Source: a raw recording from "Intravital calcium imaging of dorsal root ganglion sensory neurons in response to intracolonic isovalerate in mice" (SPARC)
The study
The authors image sensory neurons in the intact, surgically exposed L6 dorsal root ganglion of live, isoflurane-anaesthetised NaV1.8-GCaMP6s mice aged 10-30 weeks. They test whether isovalerate (200 µM), given into the colon through a rectal catheter, affects neuronal activity, and whether serotonin signalling is involved, using the 5-HT3 receptor antagonist alosetron in a separate group.

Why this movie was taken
It is one of many recordings from males and females, made to compare activity at baseline and after isovalerate, with or without alosetron. This mouse is in the isovalerate group without alosetron. Grey is GCaMP6s in NaV1.8 neurons, brighter when calcium rises. Single-panel confocal view, 369 frames, about 1 per second, 0 to about 374 s; 1.66 µm per pixel. Frames are lightly smoothed, with gamma 0.7 and one contrast for the whole movie, so brightness cannot be compared between movies. Movement is not corrected. The protocol step covered and the time of any enema are not recorded, so the file may be baseline, enema or later. It was not chosen for its content and may be uneventful.

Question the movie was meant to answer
Does calcium in individual neurons of the ganglion change during the recording, and if so, in which cells, when and for how long?

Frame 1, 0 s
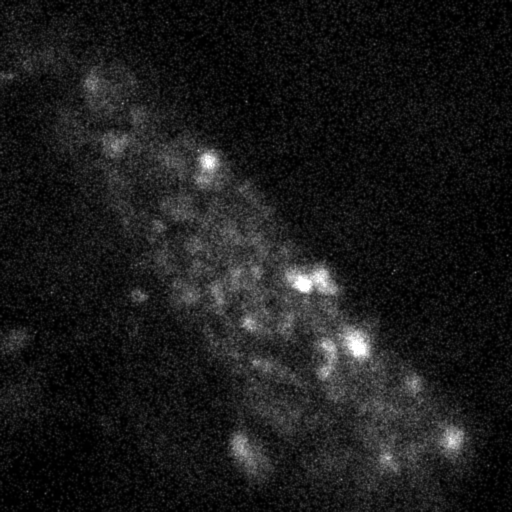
The L6 dorsal root ganglion holds the cell bodies of sensory neurons that serve the pelvic viscera, including the distal colon, along with many that serve skin and muscle. Those marked here by NaV1.8 are largely nociceptors. Their spikes start at distant endings and can invade the soma, where voltage-gated calcium channels open and GCaMP6s brightens, then fades over a second or more as calcium is cleared. In other work, isovalerate, a microbial short-chain fatty acid, activates gut enterochromaffin cells, whose serotonin excites nearby afferent endings through 5-HT3 receptors. The study asks whether that signal reaches these somata; colonic afferents are a minority in the ganglion, so any response would probably be sparse.

At this moment most of the ganglion is dim, as expected of neurons with low resting calcium under anaesthesia. A few somata stand out: an adjoining group and several separate cells along one edge of the ganglion, plus fainter ones within it. One curved profile could be the rim of a soma with a dark nucleus, or a process. A single frame cannot tell firing from steadily high calcium, strong GCaMP expression or better focus, so these bright cells are only candidates until their signal rises or falls independently of their neighbours.

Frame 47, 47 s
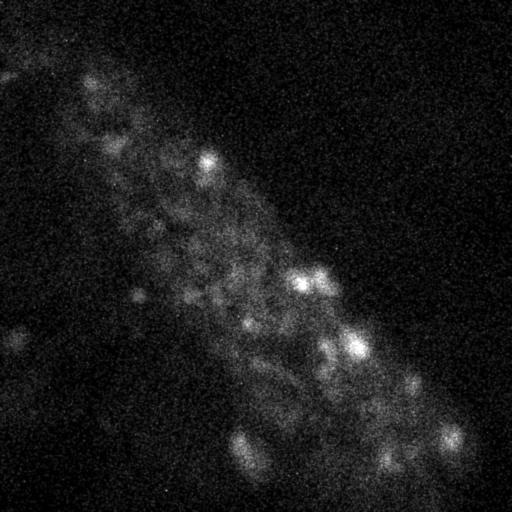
One small neuron inside the ganglion, between the adjoining bright group and the opposite margin, probably fires a brief burst as the recording starts. Its signal rises by about two thirds from 0 to 1 s and is back to its usual level by about 6 s, while the tissue around it stays level. Such a fast rise and slower fall suit spikes opening calcium channels, then clearance, and a focus shift would have altered the neighbours too. With no record of what came before, its trigger is unknown.

After that no neuron shows a clear transient up to 47 s. The bright edge somata stay far brighter than the dim majority, though most lose some signal, up to about a fifth. A single burst of spikes would have faded within seconds, so these cells are not simply caught after one discharge. Strong indicator expression or steadily raised calcium, perhaps in stressed cells, is more likely; regular ongoing firing cannot be excluded.

The curved profile loses contrast in its lower part after softening and recovering earlier, which fits small movements of the ganglion through the focal plane better than calcium entry. Nothing here indicates a response to a colonic stimulus.

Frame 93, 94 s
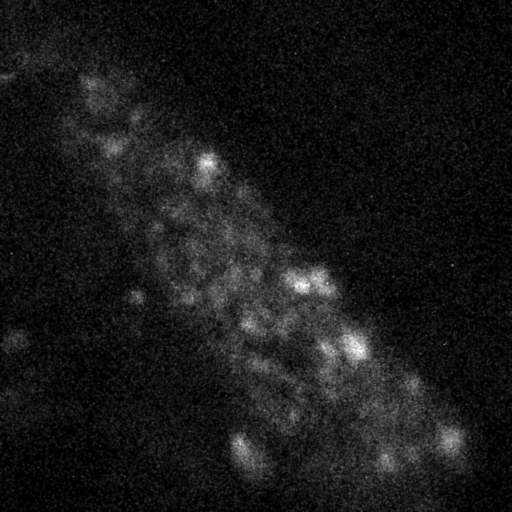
The ganglion remains almost quiet through 94 s, and no compact soma shows a strong calcium rise and decay. Two weak, local events stand out from the noise. A short stretch of a thin outline deep in the ganglion brightens at about 66-70 s, and a faint, blurred cell at the end of the ganglion nearest the lone bright edge soma brightens at about 80-85 s. Each fades within seconds without its surroundings changing, so weak calcium entry in a neuron or its process is possible. Both lie close to the limit of detection, and small tissue movements cannot be excluded.

The bright edge neurons lose another 10-20% of their signal and the lower part of the curved profile fades further. Because several cells decline together, bleaching or a slow shift in focus explains this better than calcium falling separately in each. They nevertheless stay bright for nearly 100 s, far longer than clearance after one discharge would allow, which strengthens the case for high expression or raised resting calcium, though regular firing is still possible. Most NaV1.8 neurons are probably near rest, with no sign of recruitment from the colon so far.

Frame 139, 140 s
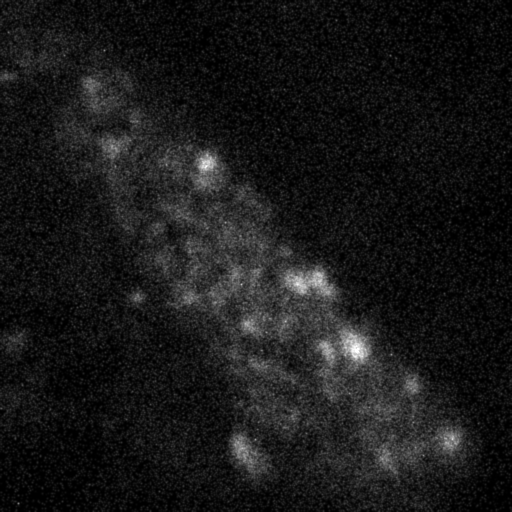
A small neuron on the margin opposite the bright edge cells fires a brief discharge near 102 s, the clearest calcium transient so far. Its compact signal, beside a faint soma, starts to rise at about 100 s, reaches nearly four times its resting level at 102 s and is almost gone by 109 s. The surrounding cells stay steady, which argues against a focus shift. The rise within about 2 s and slower fall fit a short burst of spikes opening calcium channels, followed by clearance.

Just before it, at about 95-101 s, one curved segment of the thin outline deep in the ganglion brightens and fades, while the rest of the outline and nearby cells do not follow. Its elongated shape suggests an axon or the thin edge of a cell more than a round soma, so calcium entry there is possible; a very local movement through the focal plane is the main alternative. These are isolated, brief events. They could be spontaneous or come from any tissue and do not show colonic recruitment. Most other somata stay near their earlier levels, while the adjoining bright group dims somewhat.

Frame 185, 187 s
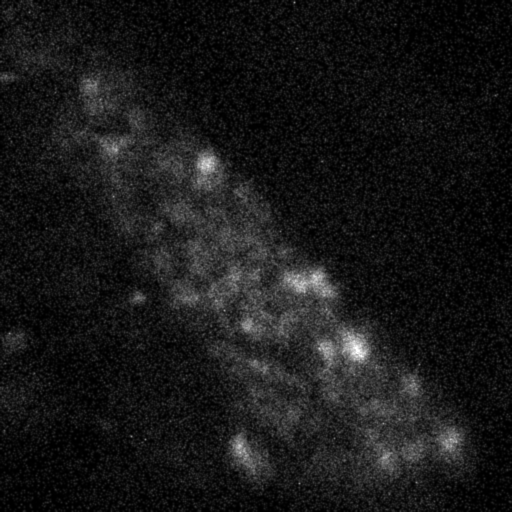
A small neuron inside the ganglion, level with the adjoining bright group but nearer the opposite side, fires a discharge near 146 s. Its compact signal starts to rise at about 143 s, peaks at four times its resting level at 146-147 s, then fades in place and is lost in the haze by about 160 s. A rise over 3 s and a decay over more than 10 s fit calcium entry during a burst of spikes followed by clearance, and fit less well with something fluorescent drifting through. The surrounding cells do not brighten with it, which argues against a focus shift.

This is a different neuron from the one active near 102 s, about 40 µm away and deeper inside the margin, so separate cells fire at separate times. Activity remains sparse and brief, more like occasional spontaneous firing than sustained recruitment, though a weak colonic input cannot be excluded. The separate bright edge neurons largely hold their signal while the adjoining group dims by about a tenth or more. Their persistence still favours high expression or raised resting calcium.

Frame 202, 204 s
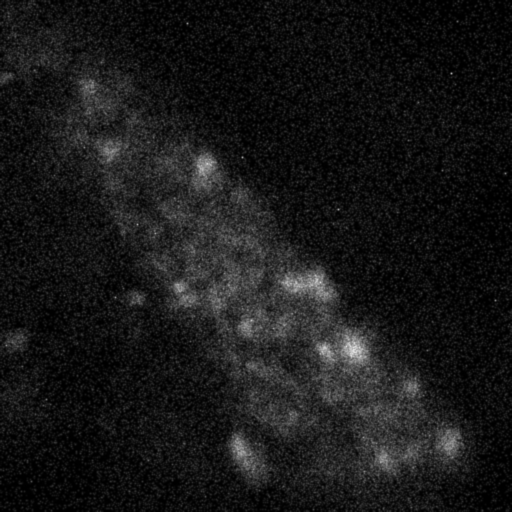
The small neuron on the margin opposite the bright edge cells, which fired near 102 s, begins to discharge again. Its compact signal, beside a faint soma, is near rest through 201 s, lifts at 202 s and is more than double its resting level by 203-204 s, which suits spike-driven calcium entry. The new signal sits within about 3 µm of the 102 s event once tissue movement is allowed for, so one neuron is very probably firing repeatedly. Ongoing spontaneous activity or a repeated peripheral input could both produce that. Its immediate neighbours do not brighten with it, and its decay is still to come.

Between about 195 and 202 s the ganglion also slides roughly 2 µm, faster than at any earlier time, and the bright edge neurons soften together by about 15-25% from 187 to 204 s. That fits a small movement with a focus shift, perhaps from a posture change, a contraction or handling; its source is not recorded. One segment of the deep curved outline, the one active near 98 s, brightens at 198-203 s, either from the same movement or from a second weak calcium rise. There is still no broad recruitment that would point to a colonic response.

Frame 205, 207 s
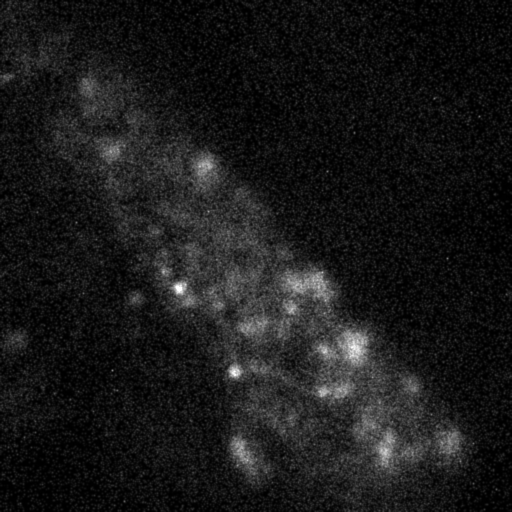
At least nine more neurons of the ganglion now discharge almost together, the first coordinated activity in this movie. The small margin neuron that began rising by 203-204 s keeps brightening through 207 s, so spikes are probably still adding calcium faster than it is cleared. At 205-206 s an adjacent pair inside the ganglion, a second margin neuron, a soma beside the adjoining bright group, one beside the large bright edge cell, an inner soma and two cells toward the far end all begin to rise. Another small soma close to the first margin neuron joins at 207 s. Many reach two to four times their resting level within 2 s.

Their compact rises stand at different depths and sites while the bright edge neurons hold steady over these seconds, so a focus shift does not explain them. The first neuron leads by 2-3 s and most others start within about 1 s, which suggests a shared input. Because the ganglion was sliding slightly just before, a mechanical event such as a contraction, distension, posture change or handling is plausible; chemical stimulation remains possible. Coupling between neighbours could contribute, but most responders are scattered. With no enema time recorded, isovalerate cannot be singled out.

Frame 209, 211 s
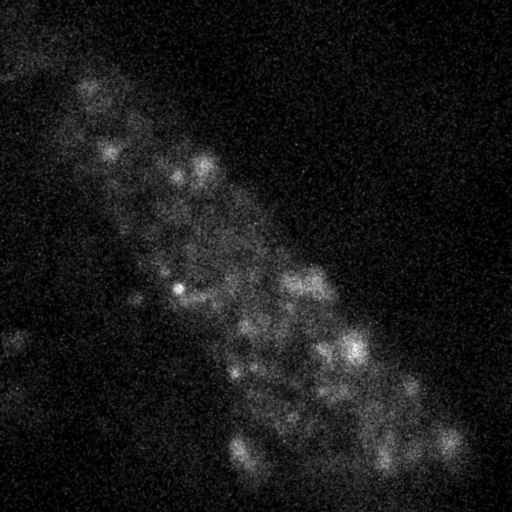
The coordinated discharge passes its peak and winds down in most of the responding neurons, while at least three more cells join late. The adjacent pair inside the ganglion, the far-end cells and the soma beside the adjoining bright group peak at 207-208 s and fade over 209-211 s. The margin neuron farther along from that group, one of the strongest at about seven times its resting level, peaks at 208 s and has lost much of its signal by 211 s. These fast rises followed by declines over several seconds fit short bursts of spikes, then calcium clearance and GCaMP6s unbinding. The other margin neuron, level with the adjoining group, dims only slightly, so it probably fired longer or is still firing.

The late cells start one after another. A soma near the end of the ganglion opposite the far-end cells rises at about 208 s, one beside the first margin neuron at 209 s, and a small soma next to a separate bright edge cell at 210 s. The edge cell and the adjoining group stay nearly steady, so a focus shift is unlikely to explain the differing decays. At least thirteen neurons have now taken part. Staggered onsets and unequal durations suggest a brief shared input reaching neurons with different thresholds or conduction delays, though its source remains unknown.

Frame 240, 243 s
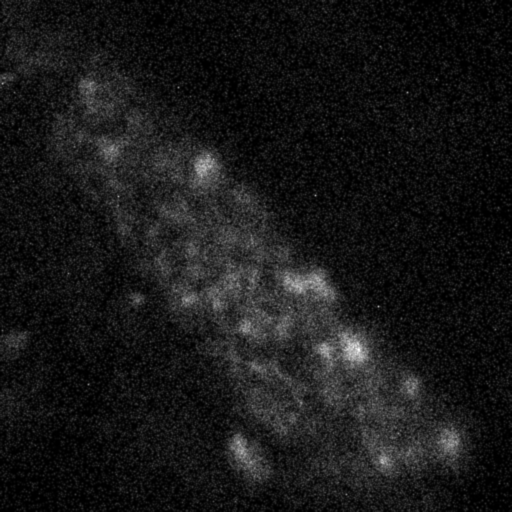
The coordinated discharge ends within seconds, and the responding neurons return to their earlier dim state. The margin neuron level with the adjoining group outlasts the others: it is still raised at 216 s and nearly lost in the tissue signal by 222 s, so its transient lasts about 18 s from its 202-203 s onset. Its signal stays above half its peak for about 11 s, against 3-6 s in the other responders, which suggests a longer burst, though slower calcium clearance could contribute. The late-joining soma beside the separate edge cell is nearly gone by 216 s, as is the second margin neuron. The bright edge neurons hold their signal, so loss of focus does not explain these selective declines.

A few weak, separate events follow. A spot on the thin outline deep in the ganglion brightens at about 216-221 s, another farther along it at 224-226 s, and a faint elongated profile on the margin near the first responder at about 222-233 s. These are local and out of step with each other, so they could be weak calcium rises in other cells or processes, or small movements of thin structures through focus. None of the main responders fires again by 243 s. Such a short, self-limited episode probably reflects a transient peripheral input, perhaps mechanical, more than lasting chemical drive; rapid adaptation to a chemical stimulus remains possible.

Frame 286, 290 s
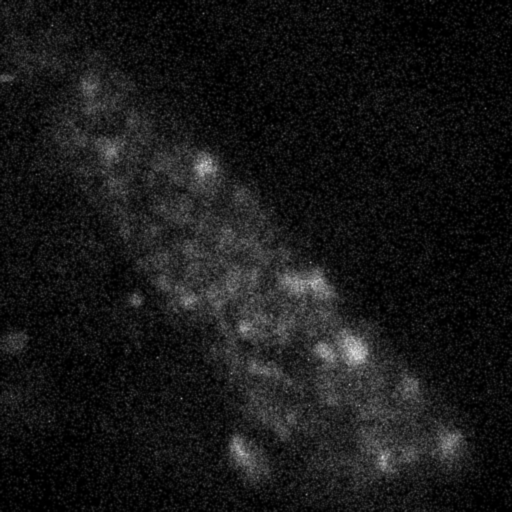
One neuron inside the ganglion discharges on its own near 265 s, ending the quiet that followed the shared episode. Its soma-sized signal starts to rise at about 261 s, doubles by 263-266 s and is mostly gone by 272 s, while its surroundings stay level. It took no part in the 204-211 s episode, so it is a separate neuron with a burst of several seconds, probably spontaneous or driven by another input.

The small margin neuron that led the shared episode stirs again, weakly, at about 274-282 s, rising by only half. The right-hand member of the inner pair shows an equally weak rise at 273-276 s. Two cells from the earlier episode rising together could mean a small repeat of the same input, but both signals are near the limit of detection. The other responders stay at rest. A faint elongated profile on the margin also brightens as the interval ends, at 289-290 s.

The bright edge neurons show no transient of their own, and the adjoining group dims slightly. The shared discharge has therefore left no visible lasting calcium rise, and activity is back to isolated, weak events. That favours a single transient input over continuing strong chemical excitation, although weak or adapted drive remains possible.

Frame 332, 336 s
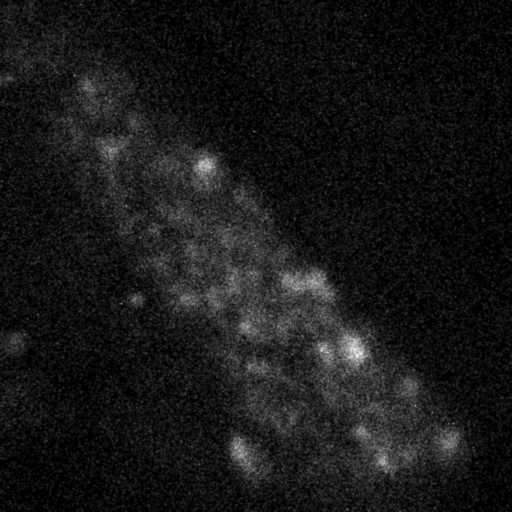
One small neuron toward the far end of the ganglion, just inside a steadily bright soma there, begins to discharge at the end of this interval. Its compact signal is at rest through 335 s and more than doubles within about a second at 336 s, while neighbouring somata hold steady, so calcium entry during a short burst of spikes fits better than a focus shift. Its decay is still to come. It is centred about 17 µm from the nearer of the two far-end cells that took part in the 206 s episode, about one small soma away, so it is probably a neighbour of that cell.

Earlier there are weaker, separate events. A stretch of the deep outline brightens at about 290-296 s, in nearly the same place as near 68 s, and a faint, blurred cell toward the opposite end of the ganglion brightens at about 304-308 s, near where one did at 80-85 s. They could be weak, repeated calcium rises in cells lying out of focus, or small movements of thin structures. The adjoining group and other bright edge neurons stay near the levels at which the interval began, and the main responders show no new transient. These lone events suggest sparse spontaneous firing or weak local inputs and give no evidence that the shared drive has returned.

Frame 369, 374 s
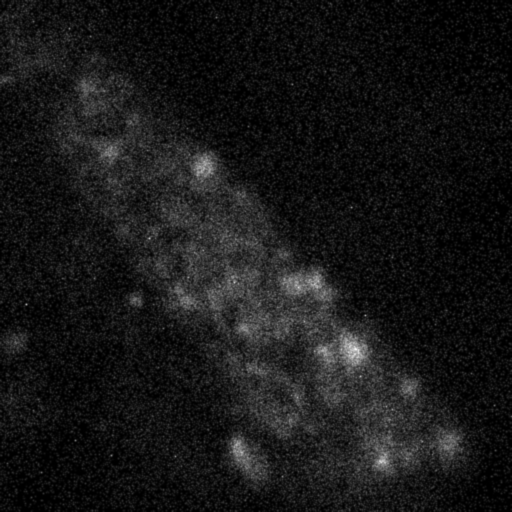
Several neurons fire in this last stretch. The far-end neuron that rose at 336 s dips by 340 s, rises again at about 341 s and is back in the haze only at about 345-346 s, while the bright soma beside it holds. Two peaks within about 5 s suggest two short bursts, with calcium clearing over a few seconds after the second.

The small margin neuron opposite the adjoining bright group fires again. It is at rest through 363 s, rises at 365 s, peaks near 367 s at about four times its resting level and is only partly raised at 374 s. It lies within a few micrometres of the 102 s and 204 s events once tissue movement is allowed for, so one neuron is very probably firing repeatedly. At 365-368 s the right-hand member of the inner pair rises with it, more weakly, as it did near 274 s. Their repeated coincidence hints at a recurring shared input, spontaneous or peripheral, reaching at least these two cells.

The bright edge neurons dim slightly further and end well below their starting levels, without any transient of their own. The large group discharge of 204-211 s does not recur. Activity is therefore sparse and brief around one shared episode, whose source, colonic or otherwise, this recording cannot identify.

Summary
Sensory neurons in the L6 ganglion carry spikes from distant endings. When spikes invade the soma, calcium enters and GCaMP6s brightens, then fades as calcium is cleared. For most of the 374 s the NaV1.8 neurons stay dim, with clear isolated discharges at about 1, 102, 146, 264, 336 and 367 s and a few weaker, less certain ones. The main activity is one shared episode. A small margin neuron rises from 202-203 s; most of at least nine others start at 205-207 s, and three more by 210 s, so at least thirteen take part. Most fade within seconds, and the first responder is nearly lost in the haze by 222 s. A large group does not fire together again, though the first responder and one member of the inner pair rise together weakly near 274 s and more clearly at 367 s. The bright edge neurons show no distinct transients but lose roughly a third to two thirds of their signal over the movie, against about 15% for the dim tissue. Bleaching or slow focus drift probably explains this, though falling calcium is possible.

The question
Yes: calcium rises in a small subset of neurons, most clearly at 204-211 s. The 207 s frame shows both margin neurons, the inner pair, two far-end cells and somata beside the bright group and the large edge cell raised; by 243 s these rises have gone. Most transients stay above half their peak for 3-6 s; the first margin neuron's lasts about 18 s in all, and the 146 s event about 16 s. Weak flickers along a thin outline deep in the ganglion may be calcium or movement. Because the enema time and the responders' targets are unknown, the movie cannot show whether isovalerate or the colon caused any of this.

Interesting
1. Scattered neurons fire within a few seconds of each other but stop at different times. The ganglion makes its fastest slide, about 2 µm, at 195-202 s, just before. They may share a peripheral input, such as a contraction, distension or handling, while differing in threshold or adaptation. In other work, spontaneous clustered firing of neighbouring neurons was seen after nerve injury but not in uninjured ganglia (PMC12140901), which makes an origin within this ganglion less likely. In three other recordings, one with alosetron, no more than five sites rose within 6 s by the same test that gave fourteen here. I am confident of the clustering, but not of its cause. Recording colonic pressure and breathing, with vehicle enemas and retrograde labelling from the colon, would test it.

2. One margin neuron fires repeatedly, near 102, 204 and 367 s and weakly near 274 s, in the same place within about 3 µm. This could reflect spontaneous activity or a recurring local input; a partner in the inner pair joins the last two. Confidence in its identity is high, in the partnership low to moderate. Blocking nerve conduction peripherally would show whether spikes start in the ganglion.

3. The clearest responders are small (about 17-22 µm across) and dim at rest, while the persistently bright neurons show no distinct transients. The bright cells may express more indicator, be stressed, or be too close to saturation to report spikes. I am fairly sure of the contrast, but not of the reason. A calcium-independent reference fluorophore and electrical nerve stimulation would separate these.

